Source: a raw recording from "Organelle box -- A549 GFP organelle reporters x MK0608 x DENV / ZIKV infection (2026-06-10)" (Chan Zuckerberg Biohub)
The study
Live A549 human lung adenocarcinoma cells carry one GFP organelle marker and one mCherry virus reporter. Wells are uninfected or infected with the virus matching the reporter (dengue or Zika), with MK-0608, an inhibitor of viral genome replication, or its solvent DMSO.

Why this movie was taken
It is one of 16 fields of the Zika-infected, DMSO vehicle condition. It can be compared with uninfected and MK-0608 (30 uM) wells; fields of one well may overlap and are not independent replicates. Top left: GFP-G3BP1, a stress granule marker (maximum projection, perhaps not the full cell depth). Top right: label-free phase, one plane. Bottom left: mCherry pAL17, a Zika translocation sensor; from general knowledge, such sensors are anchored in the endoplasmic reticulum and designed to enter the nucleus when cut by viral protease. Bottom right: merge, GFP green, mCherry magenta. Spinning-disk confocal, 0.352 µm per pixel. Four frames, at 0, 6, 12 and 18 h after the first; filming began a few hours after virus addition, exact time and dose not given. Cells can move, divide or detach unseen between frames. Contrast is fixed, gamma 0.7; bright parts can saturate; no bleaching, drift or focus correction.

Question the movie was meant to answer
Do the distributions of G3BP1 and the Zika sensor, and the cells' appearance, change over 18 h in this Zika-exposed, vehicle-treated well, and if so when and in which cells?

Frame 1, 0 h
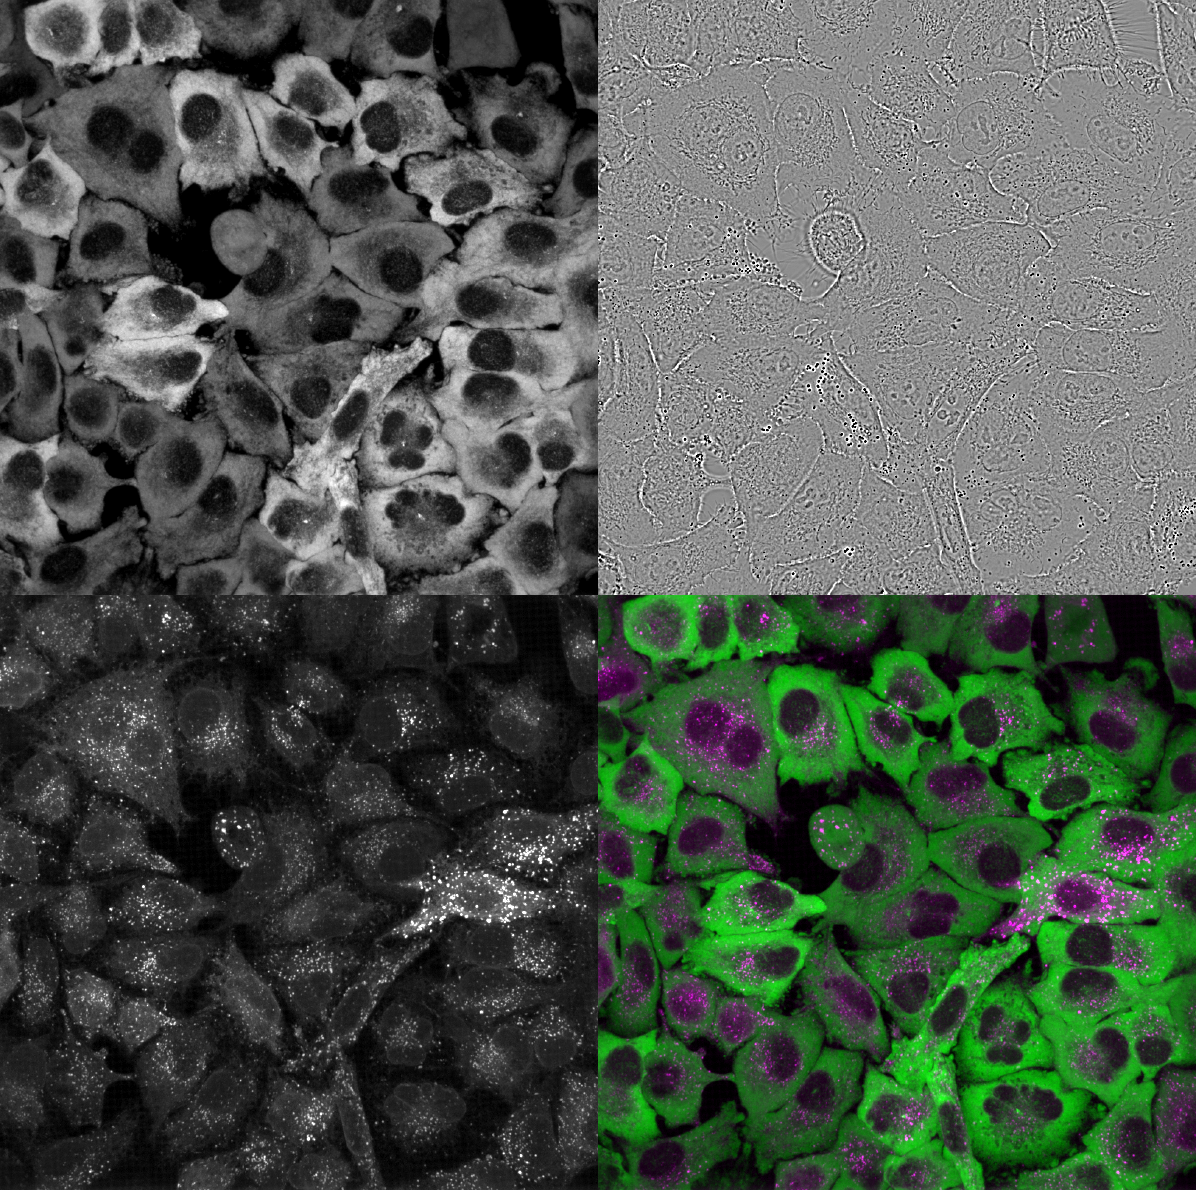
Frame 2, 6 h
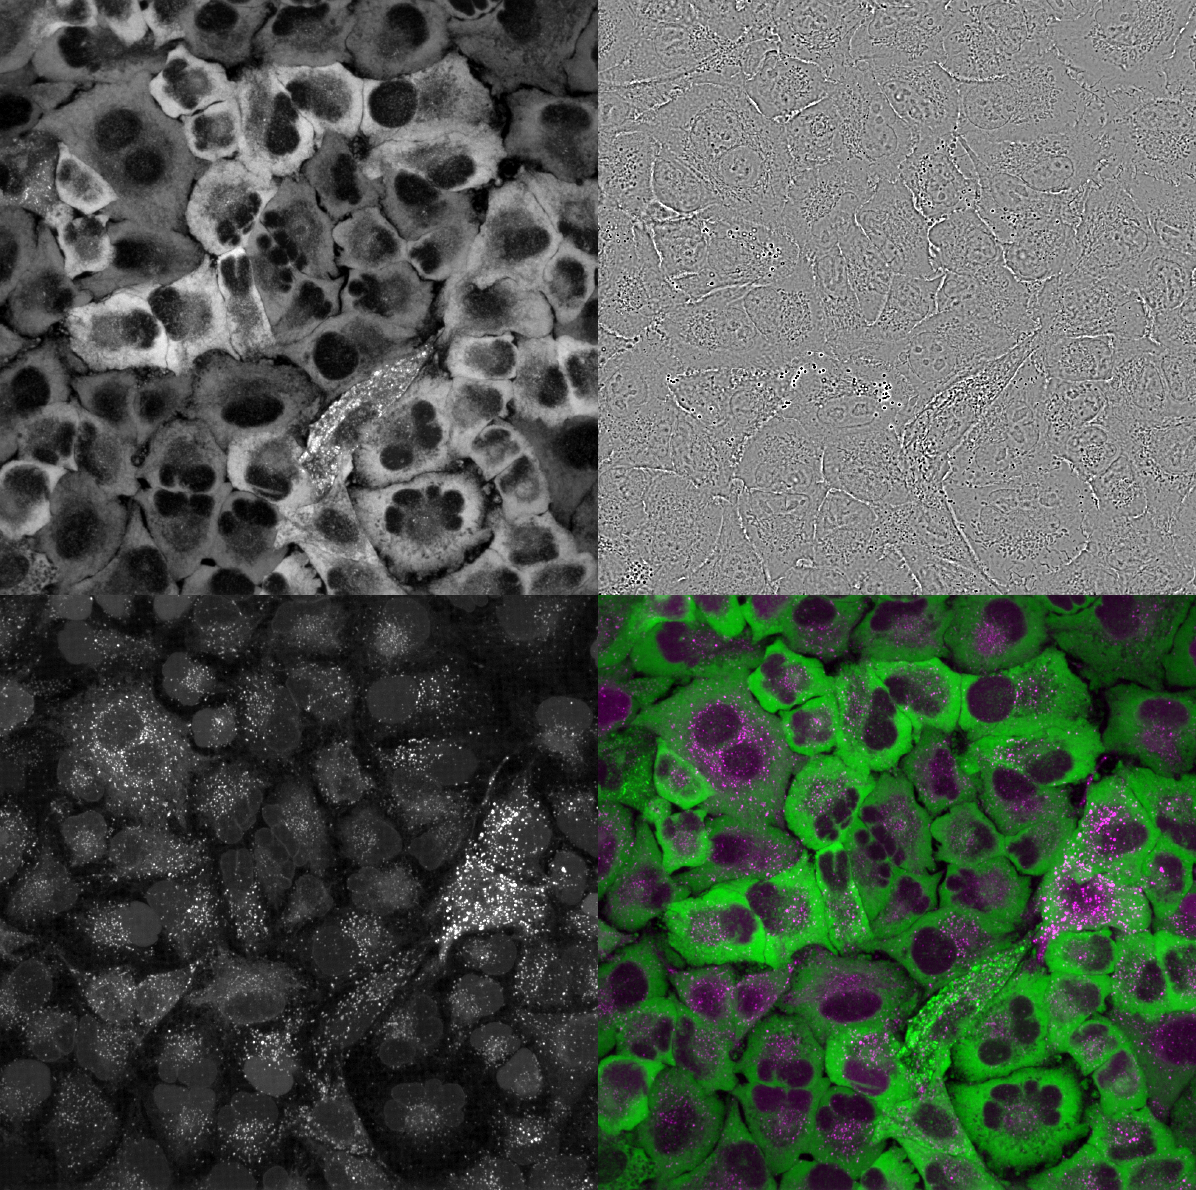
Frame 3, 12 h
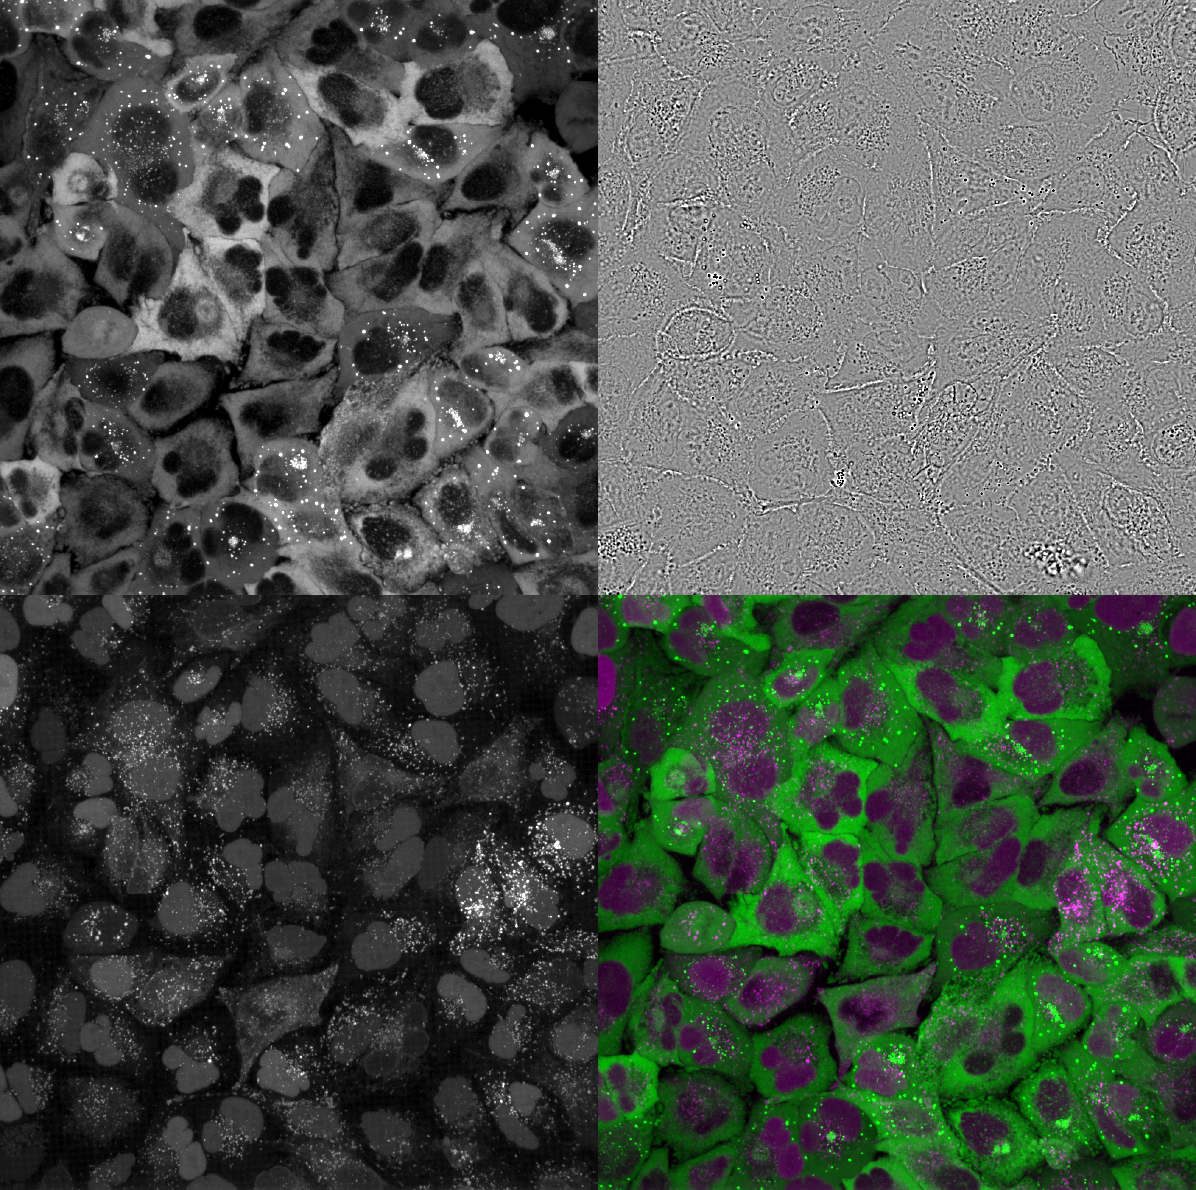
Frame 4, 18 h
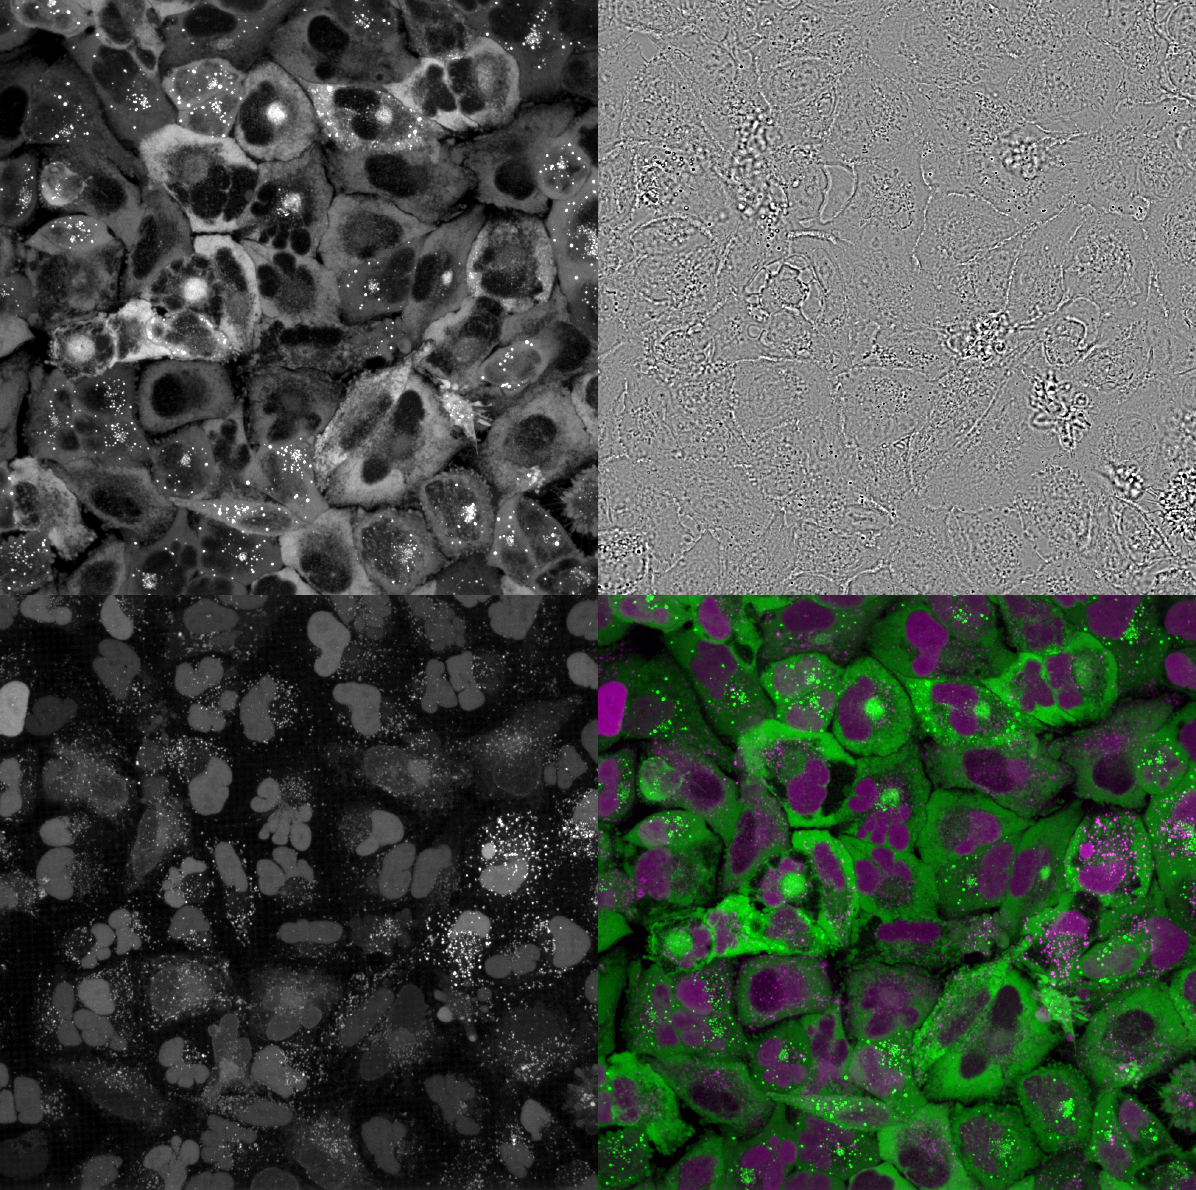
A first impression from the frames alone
A hollow juxtanuclear G3BP1 ring may precede the solid mass. At 12 h at least two bright cells hold a round G3BP1 ring or shell around a paler centre in the nuclear hollow. At 18 h what is probably one of these cells holds a solid bright mass at that site. Another bright multilobed cell still shows only a faint round zone. This order suggests G3BP1 first coats a pre-existing round compartment and then fills it, or the compartment compacts. Granules growing by simple coalescence would not be expected to give a shell first. A coat on a replication or aggresome-like body, or an inclusion poorly penetrated by G3BP1, would. Identity between frames is probable, not proven, and a projection can make a shell look like a ring.

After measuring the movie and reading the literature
Hollow G3BP1 rings beside nuclei in Zika-infected cells
In a few Zika-infected lung cells a stress-granule protein forms a small ring beside the nucleus that resembles the known doughnut-shaped Zika replication compartment, but in none of six rings followed was filling into a solid lump established.

What could not be tested comes first: there is no z-stack and no dsRNA, NS3 or centrosome stain, so the identity of the ring is inference. The test of order that could be run came out against the claim.

Zika remodels the endoplasmic reticulum into a compartment beside the nucleus. The question was whether GFP-G3BP1 first outlines such a body as a hollow ring and then fills it.

Rings exist. Of nine hand-picked positions, five exceed all 1,500 random cytoplasm points, one is weak (A, p=0.02) and three fail. Three are in the main field, one of them already at 6 h; the others are in two of three further fields of the same well. A, B and C have 27-30% central dips without saturation. Picks were by eye, and an exhaustive search found control cell edges scoring as high as some rings. Absence from one uninfected and one MK-0608 movie is therefore an unblinded visual judgement. Filled masses were profiled in six cells at 18 h, five unsaturated.

The proposed order is not supported. Of six rings, none has an established step to a mass in the next frame. B is possible, but two bright cells nearby hold masses. C most likely becomes a granule rosette, the C6_10 ring a faint body, A a rounded cell with loose granules; the C6_5 cell is lost; the 6 h ring cell shows none at 12 h and probably a mass at 18 h. Of four masses traced back, none has an established ring one frame earlier, and one came most likely from a cell with scattered granules. A brief ring could fall within six hours. Reporter is depleted in mass cores but not in ring cores A and B, another difference between the two.

The hollow needs no new mechanism. The nearest paper opened describes the Zika compartment as a torus around the centrosome in 96% of cases. Others place replication vesicles at the same centre in A549 and G3BP1 at replication complexes in Huh7. I infer, at about 50%, that the four smooth rings that pass are G3BP1 on that torus. Against this, G3BP1 was not enriched in flavivirus replication organelles in RNase L-knockout A549, and the rings are small. Dotted rings are more simply stress granules around the centrosome.

Gamma cannot create a dip. Projection could make a tilted torus look filled, so some ring/mass difference may be geometry. What is left as new is a live G3BP1 view of rings and masses in a few cells of one well.

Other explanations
1) Ring fills to become the mass as a rule (first reader): about 0.1. For: B lies near an 18 h mass; the 6 h ring cell (299,230) probably holds a mass 12 h later. Against: 0 of 6 rings and 0 of 4 masses give an established frame-to-frame step; the C6_10 sister cell had a non-hollow body at 6 h, then a granule cluster, then a mass; (276,113) came most likely from a cell with scattered granules.
2) Ordinary stress granules arranged around the centrosome or Golgi: likely for dotted rings in C6_5 and main (82,235); about 0.3 for the smooth rings, since C is granular and stress granules are known in Zika-infected A549.
3) Aggresome-like body in a vimentin cage at the MTOC: not exclusive of the main explanation; not separable without stains.
4) Projection, nucleus-vacuole overlap or chance texture: about 0.15. Against: closed ring and moat in separate cells, 5 of 9 picks above all random points. For: picks by eye, control edges score as high. Projection could also make a tilted or differently sampled torus look filled, so part of the ring/mass difference may be viewing geometry; a thin closed shell would tend to look filled in a full-depth projection, so a visible hollow suggests a torus or partial depth.
5) Saturation: cannot make the unsaturated hollows; could hide one in (276,113). Gamma is monotonic and cannot create a dip.

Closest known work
Nearest opened: PMC13517270 (passages): Zika replication compartment toroidal 96% of the time with centrosome in the core, spherical without centrosomes; credits Buchwalter et al. 2021, not opened. Same: juxtanuclear hollow body in Zika infection. Differs: immunofluorescence on fixed cells (SNB-19 named), matched passages do not mention G3BP1, no time course of a ring and a mass.
PMC13288479 (opened, passages): WNV and Zika aggresome-like compartments at the MTOC in A549, vimentin cage; G3BP1 granules in WNV. Differs: no G3BP1 ring or mass in passages read.
PMC6613768 (opened, passages): G3BP1 localizes with Zika replication complexes in Huh7. Differs: no ring or time course in passages read.
PMC10830107 (opened, passages): stress granules in 10% of Zika-infected RNase L-knockout A549; G3BP1 not enriched in replication organelles. Conflicts in part.
PMC10754076 (opened, passages): live convergence of ER clusters into perinuclear compartments in HeLa. Differs: ER marker.
Search openings only: PMC5915449, PMC13712925, PMC12282152, PMC9640912.
Left as new: live GFP-G3BP1 rings and filled bodies in a few cells of one well.

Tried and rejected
Blind ring detectors were not specific. In a check the top 63 hits include about 7-9 that look like rings or targets by unblinded eye, all in infected fields; about 13 hits come from controls and look like cell edges, texture or a vacuole. Known rings scored 0.144 (A), 0.346 (B), 0.444 (C), 0.33 (C6_10 12 h); C6_10 6 h bodies scored -0.399 and -0.087. Mass detectors also fired in controls (14-23 per uninfected frame, 12-24 per MK-0608 frame, with duplicate peaks) and give no usable count. A check showed truncated output and no pictures. A box intensity for the (276,113) cell was not used because the boxes differ and include neighbours. Not opened: the other C6 fields, the second and third control fields listed (the five-movie limit was used).

